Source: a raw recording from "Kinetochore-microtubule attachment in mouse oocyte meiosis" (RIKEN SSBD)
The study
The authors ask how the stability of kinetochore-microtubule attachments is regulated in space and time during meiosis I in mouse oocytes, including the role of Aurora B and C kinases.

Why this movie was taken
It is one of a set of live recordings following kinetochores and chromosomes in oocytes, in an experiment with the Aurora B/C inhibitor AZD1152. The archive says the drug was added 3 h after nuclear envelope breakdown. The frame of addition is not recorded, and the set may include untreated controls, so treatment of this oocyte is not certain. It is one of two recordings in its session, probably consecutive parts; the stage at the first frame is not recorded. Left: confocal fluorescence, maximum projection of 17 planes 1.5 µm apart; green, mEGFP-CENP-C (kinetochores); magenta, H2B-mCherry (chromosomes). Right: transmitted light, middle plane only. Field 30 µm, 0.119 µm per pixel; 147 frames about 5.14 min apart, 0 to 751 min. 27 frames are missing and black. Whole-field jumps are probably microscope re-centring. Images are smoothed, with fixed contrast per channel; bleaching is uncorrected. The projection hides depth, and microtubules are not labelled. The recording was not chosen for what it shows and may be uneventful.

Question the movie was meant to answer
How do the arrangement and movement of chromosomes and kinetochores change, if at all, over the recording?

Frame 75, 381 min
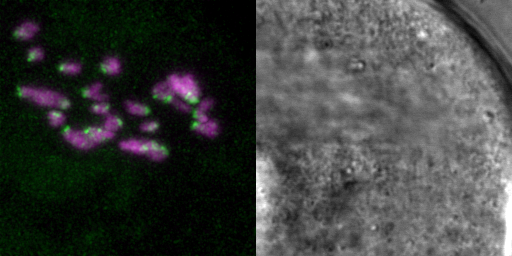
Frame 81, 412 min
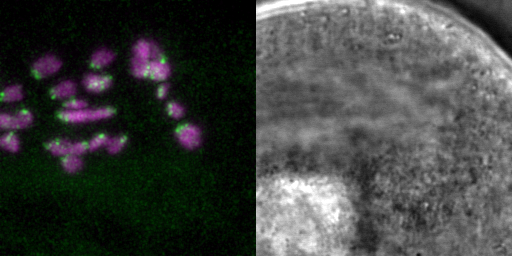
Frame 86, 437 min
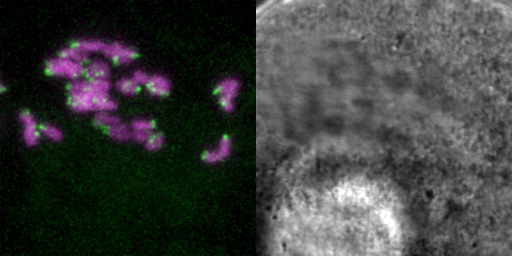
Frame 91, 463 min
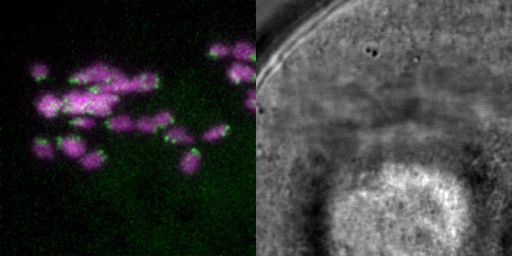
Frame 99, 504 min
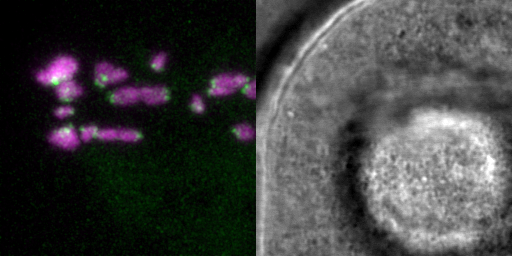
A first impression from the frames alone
Chromosome shapes suggest two cohesion states in one cytoplasm: a three-lobed, two-ended body and a V with CENP-C at its vertex. Seen: at 427 min an isolated body has CENP-C at two outer tips and a third, CENP-C-free lobe pointing sideways; a similar shape is suggested at 412 min. At 489 min a small V-shaped body carries CENP-C at its vertex. Known: a bivalent held by a crossover and pulled both ways can show side arms, and a telocentric homologue with opened arms looks like a V. Inference: some bivalents remain linked after the failed division while other homologues are free with arms open. Two or three touching chromosomes could mimic either shape.

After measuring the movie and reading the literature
Odd chromosome shapes after a reversed oocyte division
In one mouse egg cell that began a division and then took it back, the sizes of some chromosome bodies suggest that at least some pairs had come apart, but the odd shapes offered as proof that other pairs stayed joined cannot show it.

In a mouse oocyte's first division, homologous chromosomes joined as bivalents should part, one set leaving in a polar body. Here a bulge formed and was taken back, and the chromosomes stayed in one cytoplasm. The first reader asked whether two odd shapes seen later show some pairs still joined and others free. Nothing available reads cohesion directly: single planes, spreads and REC8 staining are missing. That test could not be run.

Both shapes are in the projection, with corrections. At 427 min a body has CENP-C at two tips and a CENP-C-poor side lobe. The similar shape at 412 min looks composite, a matching lobe being nearly detached one frame later. The V at 489 min recurs as a small body for three frames, its CENP-C at the vertex, but its angle is near resolution. A projection of separate chromosomes could produce either shape.

Shape is not diagnostic. In L8, still in meiosis I, ordinary bivalents are triangular or three-lobed with CENP-C at two corners, or bent into an L. The three-lobed body carries 1.77 pre-division mean bivalents, above the isolated bivalents measured, so touching chromosomes are likelier than one bivalent.

Size is a better test. Known separated homologues at L4's normal anaphase measure about 0.4-0.5 of a bivalent, most falling below 0.6 (27 of 38 and 38 of 44). In this oocyte, with no body cut by the edge, two or more isolated bodies fall below 0.6 in 5 of 11 later frames, up to four at once, against 0 of 18 frames before. Some homologues were therefore probably free (inference, 0.75, one oocyte).

Several results oppose this. On the fixed scale the reported window itself never has more than two small bodies, and the V, 0.52-0.59, overlaps the smallest bivalent (0.51). Frame 93 splits no differently from before division. H2B peaks stay at 19-26 rather than near 40, though clumping lowers them.

Whether bivalents persisted is open. An L-shaped body with CENP-C at both tips holds 1.3-1.4 mean bivalents over three captured frames, which fits a large bivalent or two dyads in contact. I put coexistence at 0.3.

The probable part is known: oocytes lacking Aurora B/C activity retract polar bodies and contain univalents, as with high-dose AZD1152 (PMC3937256). Treatment of this oocyte is uncertain and the cause is untested. No other opened movie (0 of 3) reaches this state, and the source paper could not be read.

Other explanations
1. All or nearly all homologues separated, larger two-ended bodies being dyads in contact or overlap (about 0.45). For: nearly detached lobe at frames 81-82, H2B of the three-lobed body above any isolated bivalent measured, published univalents after Aurora B/C loss. Against: peak counts of 19-26, not about 40; an L-shaped two-ended body recurs over three captured frames (85, 86, 88) at 165, 163 and 160 units, 1.3-1.4 mean bivalents, about twice the largest expected dyad.
2. Mixed bivalents and free homologues, the reader's reading (about 0.3). For: the L-shaped body beside small ones. Against: two large dyads in contact would also fit, and L-shapes and triangles are ordinary bivalent forms.
3. Only intact bivalents, small ones being chromosome 19 or chromosomes cut by the stack (about 0.2). For: the unchanged counts at frame 93 and peak counts near 20. Against: up to four small bodies in one edge-free frame.
4. Measurement artefact: smoothing, gamma and maximum projection could make the three-lobed shape outright by overlaying separate chromosomes, could blunt or create the V, and could shrink chromosomes partly outside the 17-plane stack. Not excluded for either shape. Saturation is not the cause: none in sampled frames 75-95.
5. Separated sister chromatids: not tested.

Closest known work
PMC3937256 (opened at passages) is nearest: mouse oocytes with dominant-negative AURKC, lacking Aurora B and C activity, begin to extrude polar bodies and retract them, and all contain univalents (Figure S1 caption); the phenotype is called identical to high-dose ZM447439 or AZD1152. Same: species, pathway, retraction, univalents. Different: univalents were shown in fixed oocytes, and the passages read do not describe bivalents persisting beside them. Left as new: only that coexistence, which is not established here.
PMC4534787 (opened at passages): review; premature chromosome segregation, cytokinesis failure and polyploid oocytes, partly reproduced by AZD1152.
PMC8629431 (opened at passages): bivalents and transferred dyads on one spindle, imaged with eGFP-CENP-C and H2B-mCherry. Same: both kinds in one cytoplasm; different: made by spindle transfer.
PMC4507009 (not opened, abstract): bivalents separate into univalents before division in aged oocytes.
PMC13192740 (not opened, abstract): excess cohesion in juvenile mouse oocytes causes lagging, nondisjunction or failed first division.

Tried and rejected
Scaling H2B to each frame's total: probably misleading after frame 83, because the total rises while isolated bodies do not brighten; the earlier five-body count at frame 93 is dropped. CENP-C spot counts: 51-65 in frames 18-23 and 43-93 later, varying with focus and sister splitting. H2B peak counts: double at L4's anaphase (19-21 to 38-44) but not here, which counts against full separation unless clumping hides it. Distance-based watershed: 17-19 pieces before and after. Solidity-based isolation could not serve as a positive control at L4's anaphase, where chromosomes touch, so peak-seeded splitting was used. Droplet registration (r 0.60-0.71) is too coarse to prove identity between frames. The three-lobed body's frame-85 parts sum to 238, not 211.

